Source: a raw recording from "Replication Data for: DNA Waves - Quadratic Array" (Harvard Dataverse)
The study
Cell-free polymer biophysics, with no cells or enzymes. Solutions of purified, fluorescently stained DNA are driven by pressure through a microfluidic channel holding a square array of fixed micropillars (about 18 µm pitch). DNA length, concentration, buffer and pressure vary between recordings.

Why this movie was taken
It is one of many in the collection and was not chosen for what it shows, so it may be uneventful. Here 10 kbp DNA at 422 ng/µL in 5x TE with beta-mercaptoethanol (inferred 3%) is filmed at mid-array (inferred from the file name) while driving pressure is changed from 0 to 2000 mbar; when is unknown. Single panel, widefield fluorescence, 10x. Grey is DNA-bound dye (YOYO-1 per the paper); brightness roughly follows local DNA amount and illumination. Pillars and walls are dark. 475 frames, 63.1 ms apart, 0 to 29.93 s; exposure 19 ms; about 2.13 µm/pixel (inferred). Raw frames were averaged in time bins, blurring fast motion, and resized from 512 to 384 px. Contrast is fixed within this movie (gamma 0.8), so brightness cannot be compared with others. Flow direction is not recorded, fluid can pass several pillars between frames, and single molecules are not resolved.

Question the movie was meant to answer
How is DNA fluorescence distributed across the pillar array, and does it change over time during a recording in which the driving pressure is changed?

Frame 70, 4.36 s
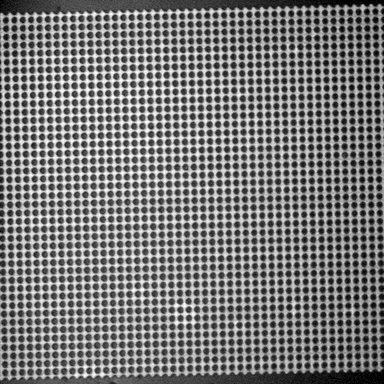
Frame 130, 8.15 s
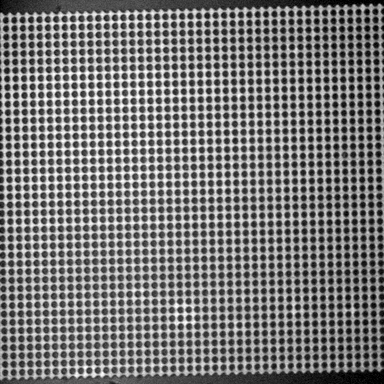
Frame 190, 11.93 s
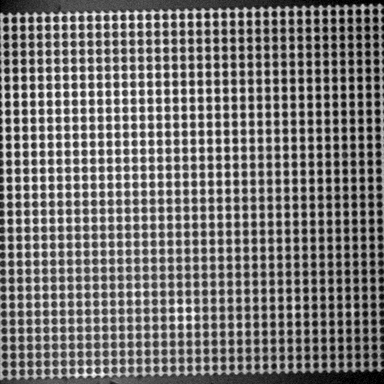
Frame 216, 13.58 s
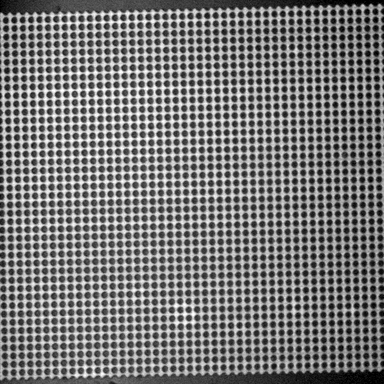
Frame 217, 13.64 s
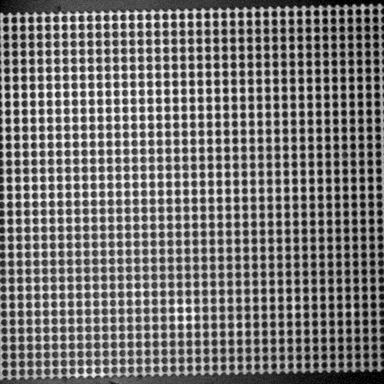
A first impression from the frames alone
The sheltered gaps hold more DNA signal in fast flow and less in slow flow than at rest. Frames: at about 25 mm/s, row-neighbour gaps settle about 3% above rest and lanes about 6% below. Late in the slowdown, with aggregates at about 0.35-0.5 mm/s, the gaps fall to about 6% below rest and the lanes rise to about 3% above. The gaps then partly refill by 29.93 s. Known: related arrays show DNA-depleted dead zones at low flow and DNA-collecting vortices at higher flow. Inference: short 10 kbp chains may pass through both regimes, migrating out of weakly sheared gaps at low flow and being retained there at high flow, without ever forming waves. The late rise in the lanes cannot come from alignment dimming, so it favours real DNA redistribution. The changes are only a few percent and pillar deformation or focus could contribute.

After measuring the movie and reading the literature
DNA signal leaves sheltered gaps as flow slows
In one recording, as the flow of a DNA solution through rows of tiny posts died down, the sheltered pockets between posts lost about 7% of their DNA glow while the open lanes rose to about 3% above rest, and the pockets then partly refilled; extra glow in the pockets during fast flow was not shown, because there it was mainly the lanes that dimmed.

Two limits first. No dye control or confocal section exists, so transport of DNA cannot be separated with certainty from an optical change. And the claim that gaps gain DNA above rest in fast flow failed in both movies that can test it.

Purified 10 kbp DNA was pushed through a square array of pillars. I folded all pillars into one averaged unit cell per frame and checked the result after registration, by field block and over 24 analysis settings.

The slow-flow half is solid in this movie. As flow dies after about 20 s, the gaps fall at 2.7%/s while lanes rise at 2.5%/s. At 27-28 s gaps are at 0.929 of rest and lanes at 1.030, in 22 of 22 blocks and, with small differences, in 24 of 24 settings. By the end the gaps have recovered to about 0.95. Speed near the minimum is about 0.1-0.2 mm/s, below the stated value; rest windows give spurious peaks nearly as strong as some flow windows, so this is approximate.

Bleaching is about a hundred times too slow and cannot refill the gaps. Blur and shift explain about 5% of the late change. Loss of alignment can bring lanes back to rest, but not push gaps below it. Against simple redistribution: the gap zone loses 0.77% of total signal while lanes and crossings gain 1.42%, so only about half of the gain is matched. Fresh, brighter solution may supply the rest.

In fast flow the gaps are at 1.01 +- 0.007, with 13 of 22 blocks above rest, while lanes dim 8-9%. A fixed speck loses contrast and pillar rims brighten, so focus or pillar shape also changes. The lane dimming is most simply flow-aligned DNA (inferred); gaps are spared.

The 0-900-2900 mbar movie repeats the order weakly: gap core 1.025, then 0.983, but lanes stay at 0.992 and the wider gap zone does not drop below rest. At its highest pressure the gap is 0.982 +- 0.009, not above rest. The three steady movies have no baseline and cannot test a change.

Depleted dead zones at low flow and DNA-collecting vortices at higher flow are already in print; the nearest paper opened is PMC10603618. The source paper could not be opened. What remains is a slow-down transient for short DNA, clear in one movie: gaps empty only during the last slow creep and then begin to refill. It is a new case of a known effect. A small-dye control and a slow pressure ramp would decide the cause.

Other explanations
1. Photobleaching of sheltered fluid as the late cause (about 3%). For: trapped fluid is lit longer. Against: rest slope -0.03%/s versus -2.7%/s, and refill under continuous light.
2. Focus, chip shift or pillar deformation. Late (about 5%): shift 0.03 px or less, blur plus shift explain 4-6%, isotropic defocus cannot split gap and lane. Fast: a real contributor that cannot alone make lanes dim more than gaps.
3. DNA or dye alignment. Fast (about 60% main cause of lane dimming): array mean drops 3.3% at onset. Late (about 10% main cause): its release explains lanes recovering from 0.92 to 1.00 but not gaps below rest; a sister paper reports polarisation near zero at low speed.
4. Fresh, brighter solution arriving (about 20% as part of why lanes exceed rest). For: the other step movie shows a field-wide +2.7%, and lane gain exceeds gap loss. Against: pillars are at 0.990 here; it cannot darken gaps.
5. Pre-flow 'rest' still holds gap DNA from an earlier run (about 15%). For: gap/lane is already 1.15. Against: flat over 3 s, and the gap rises again after the dip.

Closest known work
Nearest: PMC10603618 (opened, passages), lambda DNA around triangular pillars: depleted stable dead zones first, then vortices with accumulated DNA at higher speed. Same: low-flow depletion. Differs: triangles, longer DNA, no slowdown or refill in the passages read.
PMC10893274 (opened, passages): quadratic array, 7 um radius, 4 um gaps, 400 ug/mL. Dark low-DNA gap regions, accumulation and shedding in gap vortices, polarisation near zero at low flow. Differs: wave regime, no few-percent gap/lane time course in the passages read.
PMC9003297 (opened, passages): simulated polymer flow around cylinders with cross-flow migration, depletion between fast and near-stagnant zones. Simulation only.
PMC5663963 (search abstract only): DNA migrating against pressure-driven flow at a capillary mouth; different geometry.
Left as new: the slow-down transient (emptying late, then partial refill) for 10 kbp DNA, seen clearly in one movie.

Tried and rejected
Fixed-pixel ratios replaced by folded, registered, block-wise ones. Ranking steady movies by gap/crossing (0.668, 0.727, 0.782 at 100, 500, 1500 mbar): not used as evidence, because gap/lane in the same call does not give the same spacing (1.019, 1.125, 1.170), chip angle and resizing differ, and the main rest gap/lane ratio changes with masking (1.15 in a check, 1.08). Defocus/shift as whole explanation: 15% fast, 4-6% late. Bleaching: rejected. First velocity estimate was too confident: a rest window reached z 6.1; redone with rest and aggregate controls. Exact conservation: rejected.
DATA PROCESSING: gamma, black offset and saturation cannot produce the late effect (24/24 settings). Averaging raw frames into 63 ms bins blurs moving spots, but the signal here is steady over many frames. Resizing 512 to 384 px mixes neighbouring regions, which would shrink rather than create opposite gap and lane changes. Widefield imaging projects the whole depth, so redistribution in height is not separable. The recording is whole, not an excerpt.

